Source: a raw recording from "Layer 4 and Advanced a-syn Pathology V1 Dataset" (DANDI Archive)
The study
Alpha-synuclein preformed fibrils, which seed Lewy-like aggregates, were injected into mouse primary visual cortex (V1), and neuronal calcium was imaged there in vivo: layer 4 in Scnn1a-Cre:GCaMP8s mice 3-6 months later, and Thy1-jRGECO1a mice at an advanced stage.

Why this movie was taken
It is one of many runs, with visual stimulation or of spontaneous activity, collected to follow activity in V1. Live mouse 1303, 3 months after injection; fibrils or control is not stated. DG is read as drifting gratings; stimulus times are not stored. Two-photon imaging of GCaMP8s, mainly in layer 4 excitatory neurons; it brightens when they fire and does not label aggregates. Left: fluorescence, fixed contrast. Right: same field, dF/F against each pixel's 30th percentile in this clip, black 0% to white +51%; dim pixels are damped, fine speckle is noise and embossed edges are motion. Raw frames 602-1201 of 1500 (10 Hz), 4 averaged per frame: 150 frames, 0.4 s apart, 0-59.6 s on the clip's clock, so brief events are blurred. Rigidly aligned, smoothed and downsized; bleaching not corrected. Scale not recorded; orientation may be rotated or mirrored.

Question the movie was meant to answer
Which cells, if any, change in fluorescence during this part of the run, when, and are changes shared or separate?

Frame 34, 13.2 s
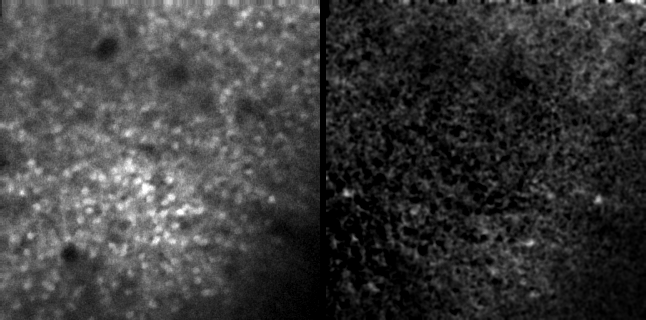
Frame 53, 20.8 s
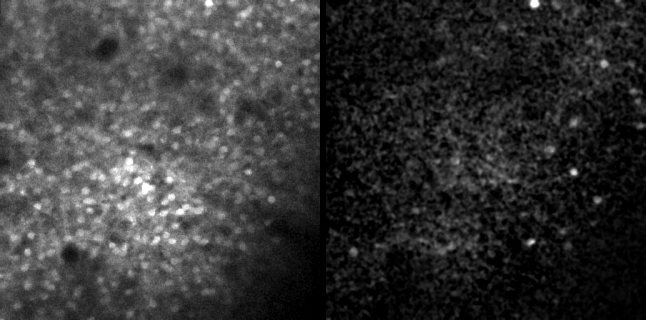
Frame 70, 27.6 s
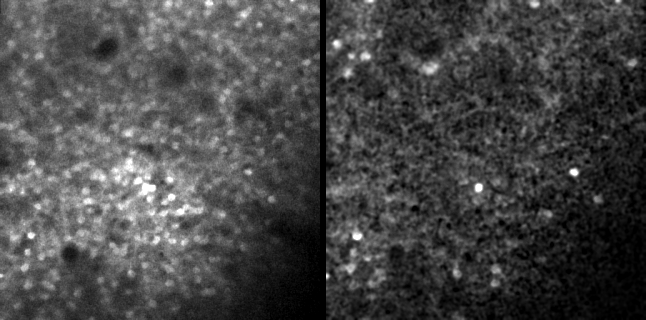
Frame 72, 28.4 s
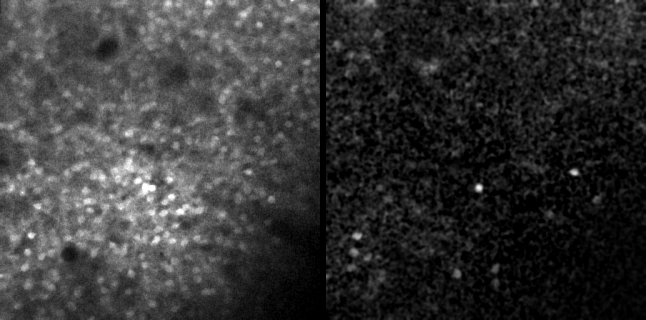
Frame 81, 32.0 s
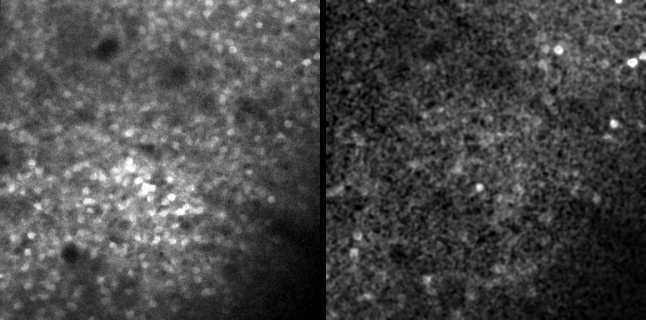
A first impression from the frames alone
A few neurons seem to fire about 1 s after each swell's crest, two of them beside a crest-phase neighbour. Seen: the flank neuron stands out at 20.4-20.8, 28.8, 32.4-32.8 and 40.8 s, with weak traces at 13.2, 45.2 and 53.2 s. These moments cluster 0.4-1.2 s into the 4.0 s cycle, when haze is often falling. The field-edge neuron is visible at 20.8, 25.2, 32.8-34.0 and 37.2-37.6 s, while its close neighbour is up at 27.2-27.6 and 32.0 s. The cell below the lower-profile neuron shows at 20.8, 25.2, 28.4-28.8 and 37.2 s, while its partner is strongest near 27.6, 37.6 and 42.8 s. The notes treated these as unrelated cells with their own timing. Inference: a delayed or offset-responding subset could sit among onset-responding cells. Known: offset and delayed responses to visual stimuli occur in V1. The cells and times were picked by eye from sampled frames, so chance phase clustering is possible.

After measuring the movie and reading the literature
Two named neurons fire after the crowd peaks
In a patch of mouse visual cortex where most timed cells brighten together every four seconds, two of the three named cells, and about eight others by one measure, reliably brighten roughly a second later; whether the end of a visual stimulus causes this cannot be tested, because stimulus times were not stored.

The test that would settle the cause, alignment to stimulus times, cannot be run because they were not stored. What follows is about timing.

In this run, layer 4 of visual cortex brightens as a crowd every 4.0 s. The rhythm dominates the mean signal and 155 of 326 cell-like regions are locked to it. Three of three other grating runs share it and two of two spontaneous runs nearly lack it, so it is very probably stimulus-driven.

The reader named three cells that fire about a second after the crest. Two of three hold up. The flank neuron peaks 0.4-1.2 s into the cycle in 14 of 15 cycles, and the inner field-edge neuron 0.4-0.8 s in 14 of 15. In seven cycles outside the stretch mainly used to pick them, the counts are 6 of 7 and 7 of 7. The lag is visible before neuropil subtraction. The third cell fails, with 2 of 7 held-out cycles (p=0.32).

They belong to a minority. With my main settings, 10 of 76 reproducibly timed regions are late, 63 are near the crest, and none falls just after the late window. Shuffled cycles give 0.7 on average and at most 3, and positions off cells give 1 of 326. The size and sharpness of this minority are less secure. It ranges from 6 to 15 with processing, and without neuropil subtraction it looks like a tail of the crest group. Late cells are not specially close to crest cells (p=0.36).

Motion is flat across the cycle, the dark corner barely oscillates, and averaging four frames cannot create a lag of a second. The excerpt holds only 15 cycles.

I favour offset responses, at 50%. If stimulation began with the recording, many responses first rise near 1.6-2.5 s of each period, and the late cells follow the end of a second-half grating. Several measurements go against this. In rec_16239355, 28 of 119 cells rise at 0.8-1.2 s. Late amplitude is unrelated to the preceding crest (0.00) and negatively related to the next (-0.47). No other grating run clearly shows the cluster (0 of 3). A particular phase of the drifting bars, or late cells marking onset, remain open; in a periodic signal a 1.2 s lag is also a 2.8 s lead.

I withdrew a claim that the late cells are not an assembly in spontaneous activity, because only half of their transferred positions landed on cell-like pixels.

The record names no paper. The nearest paper opened, PMC4537103, reports late reactivation after grating flashes in virtually all layer 2/3 cells. What remains is an ordinary kind of visual response, counted in one field of one mouse. Fibril treatment is not stated, so nothing follows about pathology.

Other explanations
1. Phase of a drifting grating (simple cells locked to one bar passage) or a slow delayed response. About 25%. For: two other grating runs show two phase modes about 1.2 s apart. Against: nothing decisive; temporal frequency is not recorded.

2. Reversed reading: late cells mark stimulus onset, the crest being a slow or gray-period signal. About 18%. For: stimulus times are missing, a lag of 1.2 s is also a lead of 2.8 s, and rises at 0.8-1.2 s exist in rec_16239355. Against: most locked cells carry the crest.

3. Chance from picking by eye. Under 2% for flank and inner edge (held-out p=2e-4 and 4e-4); likely for the third cell (p=0.32).

4. Indicator decay or neuropil subtraction. Under 3% as the cause of the two cells' lag, which is visible unsubtracted; but it does affect how many cells count as late (6-15).

5. Motion or light leak. Under 2%. Mean shift per phase bin is flat, 0.20-0.25 px; cycle deviation is below 1 raw unit in the dark corner and up to 20 in the bright patch. Off-cell positions give 1 late of 326.

6. Projection, averaging or excerpting. The 4-frame average blurs timing to 0.4 s bins and cannot make a lag of about 1 s. The 30th percentile baseline shifts level, not phase, and I worked from the left panel. The excerpt could matter: only 15 cycles were analysed, so a late preference might not persist through the run.

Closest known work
Nearest opened: PMC4537103 (keyword passages). Same: awake mouse V1 cells respond hundreds of milliseconds after a grating flash. Differs: flashes of 17-50 ms, layer 2/3, early plus late responses in virtually all neurons rather than a late-only minority.

Also opened by keyword:
- PMC7092962: gratings and layer 4 responsiveness; retrieved passages do not treat offset cells.
- PMC6971207: Scnn1a layer 4 calcium imaging with gratings, about familiarity; no offset subset in retrieved passages.
- PMC8643497: cortical calcium imaging after striatal synuclein seeding; no visual stimuli in retrieved passages.
- PMC5519560: no match to the offset or latency terms searched.
Abstract only: PMC9072422, luminance ON/OFF domains.

Offset responses in V1 are established knowledge. What is left as new is only this instance: about 10 of 76 reproducibly timed ROIs in one layer 4 field.

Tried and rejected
- Third named cell as late: rejected.
- Late cells preferentially beside crest cells: p=0.36.
- Late cells not forming a spontaneous assembly (late-late 0.004, crest-crest 0.15): withdrawn. Only 5 of the 10 late positions landed on locally bright pixels after the rigid transfer to rec_16239157, against 81% of crest positions, so low correlation may mean missed cells.
- Per-crest lag of 1.2 s: withdrawn, because the rejected cell gives the same value.
- Repeating direction sequence: maximum lag similarity 0.12 in three grating runs.
- Late amplitude against preceding crest: flank 0.47, edge -0.45, group 0.00; against following crest -0.47. No support for offset.
- Tracking cells into rec_16239146: fields do not register.
- First cycles of rec_16239146: no clear stimulus onset in the mean.
- Fixed z>3 peak finder: missed the broad partner-cell peaks, so cycle averages were used.

